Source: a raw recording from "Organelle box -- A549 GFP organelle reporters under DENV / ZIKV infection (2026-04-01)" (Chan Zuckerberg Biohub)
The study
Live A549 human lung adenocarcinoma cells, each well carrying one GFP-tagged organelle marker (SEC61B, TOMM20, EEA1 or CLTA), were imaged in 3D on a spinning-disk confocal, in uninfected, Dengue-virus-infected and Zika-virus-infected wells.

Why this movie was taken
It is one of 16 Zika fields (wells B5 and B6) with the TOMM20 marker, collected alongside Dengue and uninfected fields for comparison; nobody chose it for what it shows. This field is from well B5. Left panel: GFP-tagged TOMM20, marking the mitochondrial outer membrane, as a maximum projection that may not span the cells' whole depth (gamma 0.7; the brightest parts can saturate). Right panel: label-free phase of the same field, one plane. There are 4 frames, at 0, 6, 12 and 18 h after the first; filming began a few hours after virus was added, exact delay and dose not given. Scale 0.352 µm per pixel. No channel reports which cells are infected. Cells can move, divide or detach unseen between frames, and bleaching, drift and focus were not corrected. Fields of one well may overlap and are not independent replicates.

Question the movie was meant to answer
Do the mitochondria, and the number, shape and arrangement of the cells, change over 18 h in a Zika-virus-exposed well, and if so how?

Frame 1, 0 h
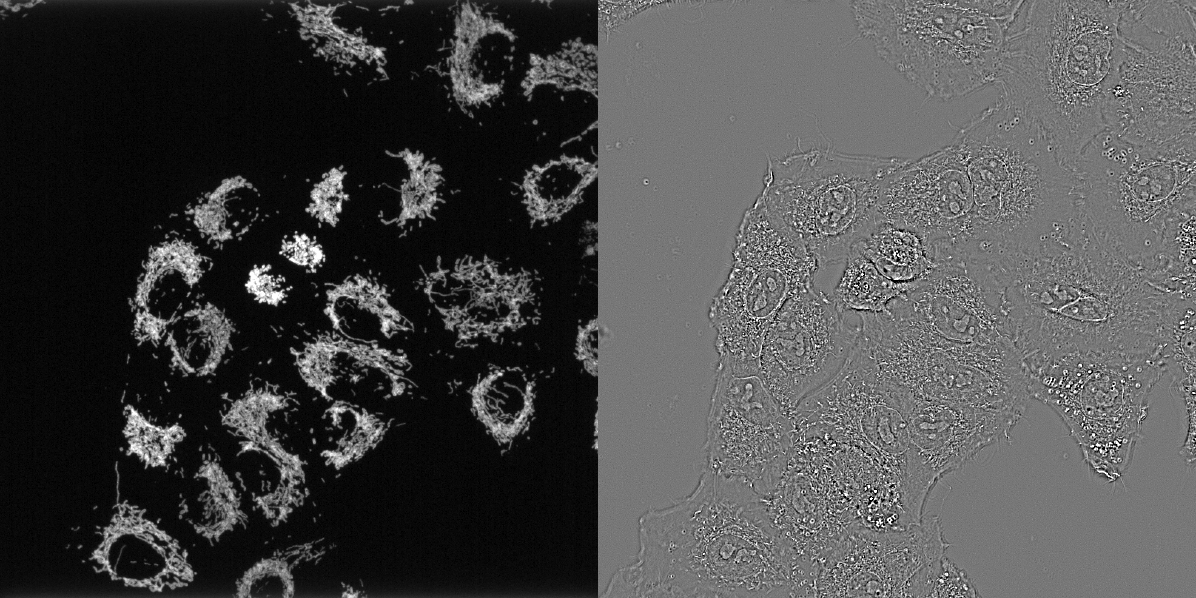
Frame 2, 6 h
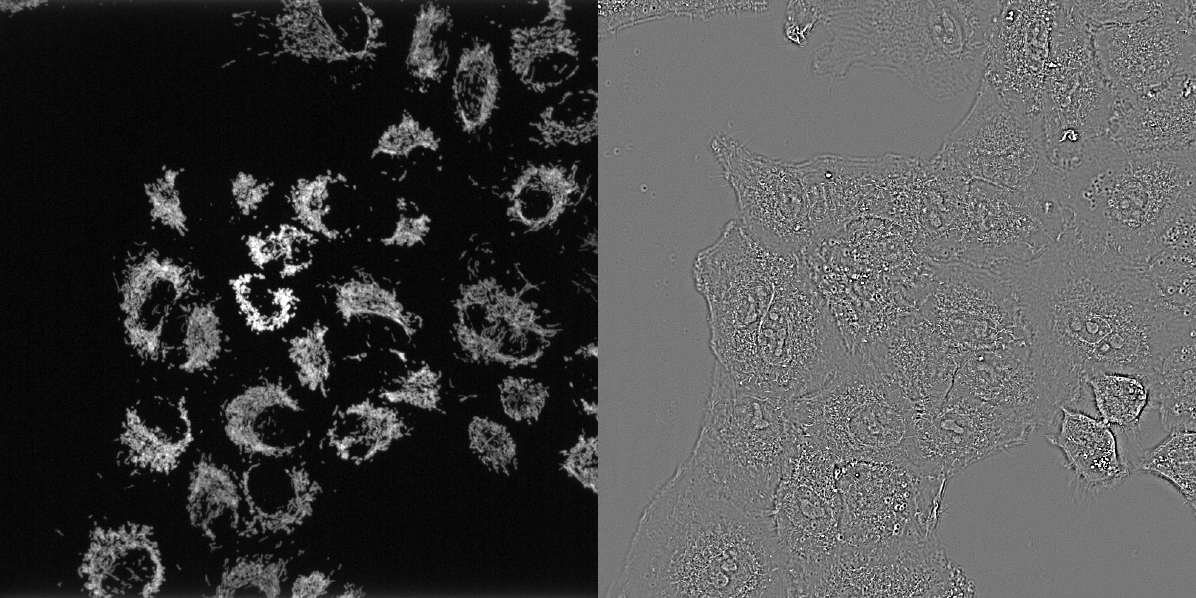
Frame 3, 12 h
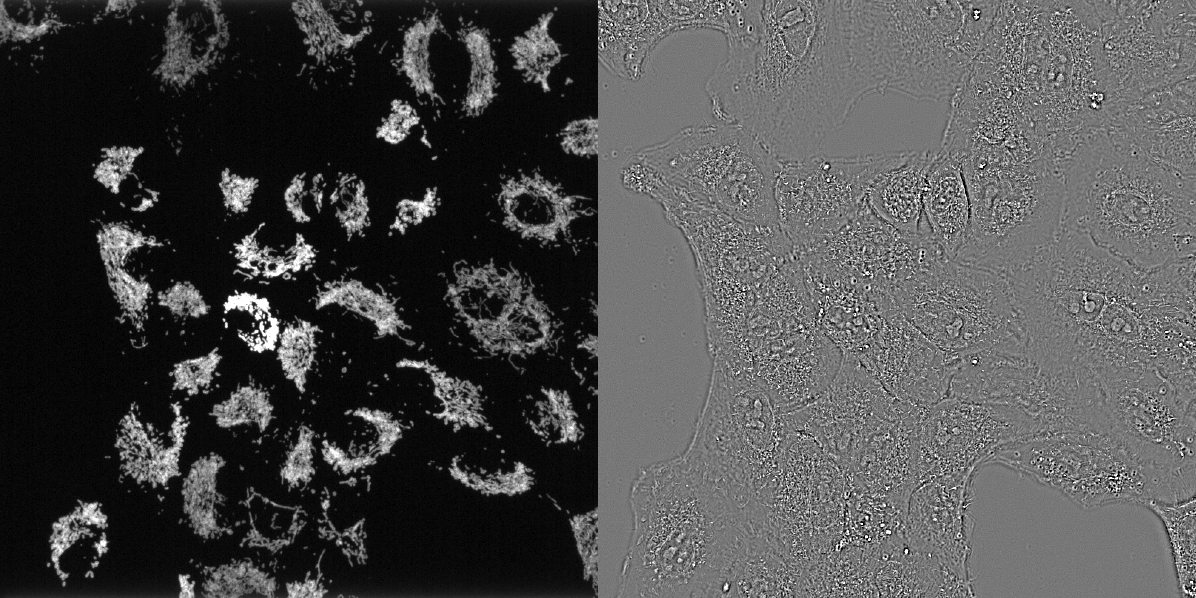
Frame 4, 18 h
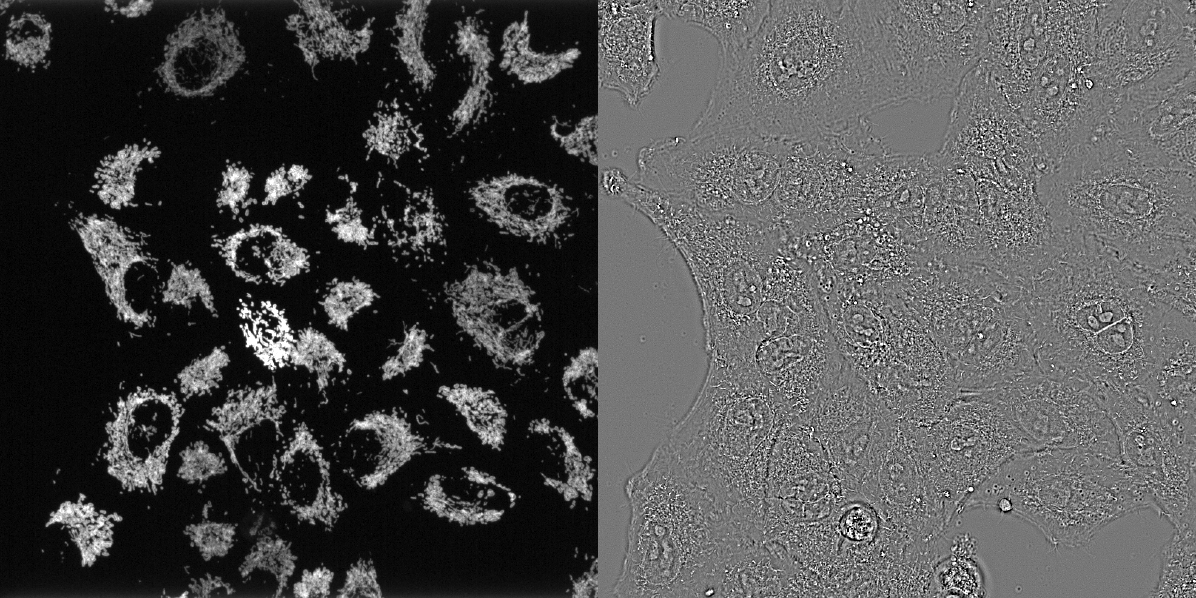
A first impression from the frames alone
Probable sister cells with one starting mitochondrial state diverge in network form and TOMM20 level. Seen: at 0 h both cells are compact, with similarly bright, dense, short mitochondria. By 12 h the upper cell has threads and small loops, while the lower holds thick bright clumps that become separate rods by 18 h. The lower stays far brighter than every neighbour. Established: mitochondria normally re-fuse within hours of mitosis, and sisters share recent history. Inference: one sister failed to rebuild a network for at least 18 h, perhaps from tag overexpression, unequal inheritance of damaged organelles, or infection of only one cell.

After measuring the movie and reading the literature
Probable sister cells drift apart in mitochondrial brightness
In one pair of neighbouring cells that look newly divided, the tagged mitochondria start almost equally bright, but 12 to 18 hours later one cell is about 1.6 to 1.7 times brighter per mitochondrial pixel; most of the apparent difference in mitochondrial thickness is display saturation, and no link to Zika was tested.

What could not be tested comes first: nobody filmed the division, nothing marks infection, and the bright cell is partly clipped. This is one pair, in one movie.

Two small cells sit side by side at 0 h, compact and dark-rimmed in phase, like doublets in other fields. They carry the two brightest mitochondrial signals in the field. Sisterhood is a good inference, not a fact.

They begin alike. With the display gamma undone, median TOMM20 level differs 1.12-fold and summed signal 1.08-fold. Nine other candidate pairs differ 1.02-1.17 in median level; published normal telophase asymmetry is about 1.2. Unequal inheritance of amount is not needed.

They then part. The median ratio is 1.32, 1.64 and 1.70 at 6, 12 and 18 h, steady across thresholds and below the display ceiling. Means differ less, 1.31 and 1.50 at 12 and 18 h, but are clipped. The lower cell stays at least 1.9 times the field median while the upper falls from 1.73 to 1.26: one cell normalises and the other stays exceptional. Summed signal differs only 1.24 (clipped) to 1.47 (estimated) at 18 h, within what other pairs show. Area differs 1.17-fold, so spreading is a minor part.

The claim about form mostly fails. With brightness matched, width is equal and both cells are nine-tenths one connected piece at 12 h; the gap measure at 12 h points the other way. 'Thick clumps' are mainly saturation and crowding. At 18 h the lower cell has coarse rods and unusually deep gaps, short of the punctate cells of a B6 field. Failure to rebuild a network is not shown.

How unusual is it? Five other pairs could be followed and stayed at 1.05-1.20, so 1 of 6 diverged. Yet 13 of 109 nearest-neighbour pairs differ as much at 18 h, so a lost identity would make this ordinary. Projection could contribute: it may miss part of one cell or stack more mitochondria per pixel in the other, although fine-detail contrast is similar.

The record has no paper. The nearest opened work reports uneven mitochondrial content in human sister cells at division; mitotic causes and Zika-linked fragmentation are also known. Left as new is an equal start followed by drift, once. I commit to ordinary post-division divergence of tag density, about 0.55, with cause unknown and low interest. Unsaturated stacks from mitosis, with an infection stain and many pairs per condition, would settle it.

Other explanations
Rivals overlap and do not sum to 1.
1. Saturation. Explains the thick look (equal widths after matching), but not the medians, which are unclipped. As the whole story 0.05.
2. High tag level coarsens L. For: L is brightest, with coarse rods at 18 h. Against: U began nearly as bright without them. No tag-free marker. 0.25 as contributor.
3. Unequal inheritance. Of amount: against, start 1.08 summed. Of quality: untestable. 0.1.
4. One cell infected, the other not. For: published Zika fragmentation and swelling. Against: no reporter, L only modestly altered at 18 h. 0.1.
5. L failed to rebuild a network. Against: 0.90 of its area is one piece at 12 h, as in U, though crowding in a projection can fake connection. 0.1.
6. Not sisters, or identity lost. A U/L swap still gives divergence; unrelated cells, or a replaced U at 18 h, make it ordinary variation. At 6 h U is itself uneven (left 0.57, right 0.44), so an overlapping cell is possible. 0.2.
7. Depth or focus. Fine-detail contrast is similar (U 0.31, 0.31; L 0.29, 0.34 at 12, 18 h), which argues against blur but not against a projection that misses part of U, or stacks more mitochondria per pixel in L. 0.15.

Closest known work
Nearest: PMC3001896 (opened by passages). Human cultured cells generically segregate mitochondrial mass unevenly at division, and sisters differ afterwards. Same: sister-level variability in a tagged mitochondrial marker. Differs: there the asymmetry is at birth; here one pair starts near-equal and parts later. That drift in a single pair is all that is left as new.
PMC8186483 (opened by passages): telophase asymmetry about 1.17-1.20 in wild-type-like HEK293T, 1.6 in Myo19 knockouts; gives the scale for our start. Differs: no 18 h follow-up of sisters in the passages read.
PMC4228054 (opened by passages): Myo19 loss gives clumped, unequally inherited mitochondria in HeLa. Differs: perturbed, at mitosis.
PMC8301041 (opened by passages): Tom20 gradients form within Vero cells straight after division. Differs: within a cell.
PMC7785723 (opened by passages): Zika fragments mitochondria in proportion to viral protein in neural stem and SNB-19 cells at 24 h. Differs: infection measured, no sisters.
PMC8595210, PMC12322191, PMC12706016: not opened, listings only.

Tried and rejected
Widths and piece counts as evidence of swollen or unfused mitochondria: no consistent difference after matching. Gap fraction at 12 h: opposite to the claim (U 0.222, L 0.202). Summed signal as proof of a large content difference: clipped 1.05-1.24, and other pairs vary as much. Spreading as the main cause: area differs only 1.17-fold at 18 h. Zika specificity: untestable, no infection channel and few pairs. My first draft called all late ratios lower bounds; this holds for means and sums, not medians. Possible second discordant pair in ZIKV2_3 frame 3: summed ratio 3.95, but about 1.6 with a wider box that also takes in a neighbour's mitochondria, with equal median level (1.05); left as a lead.

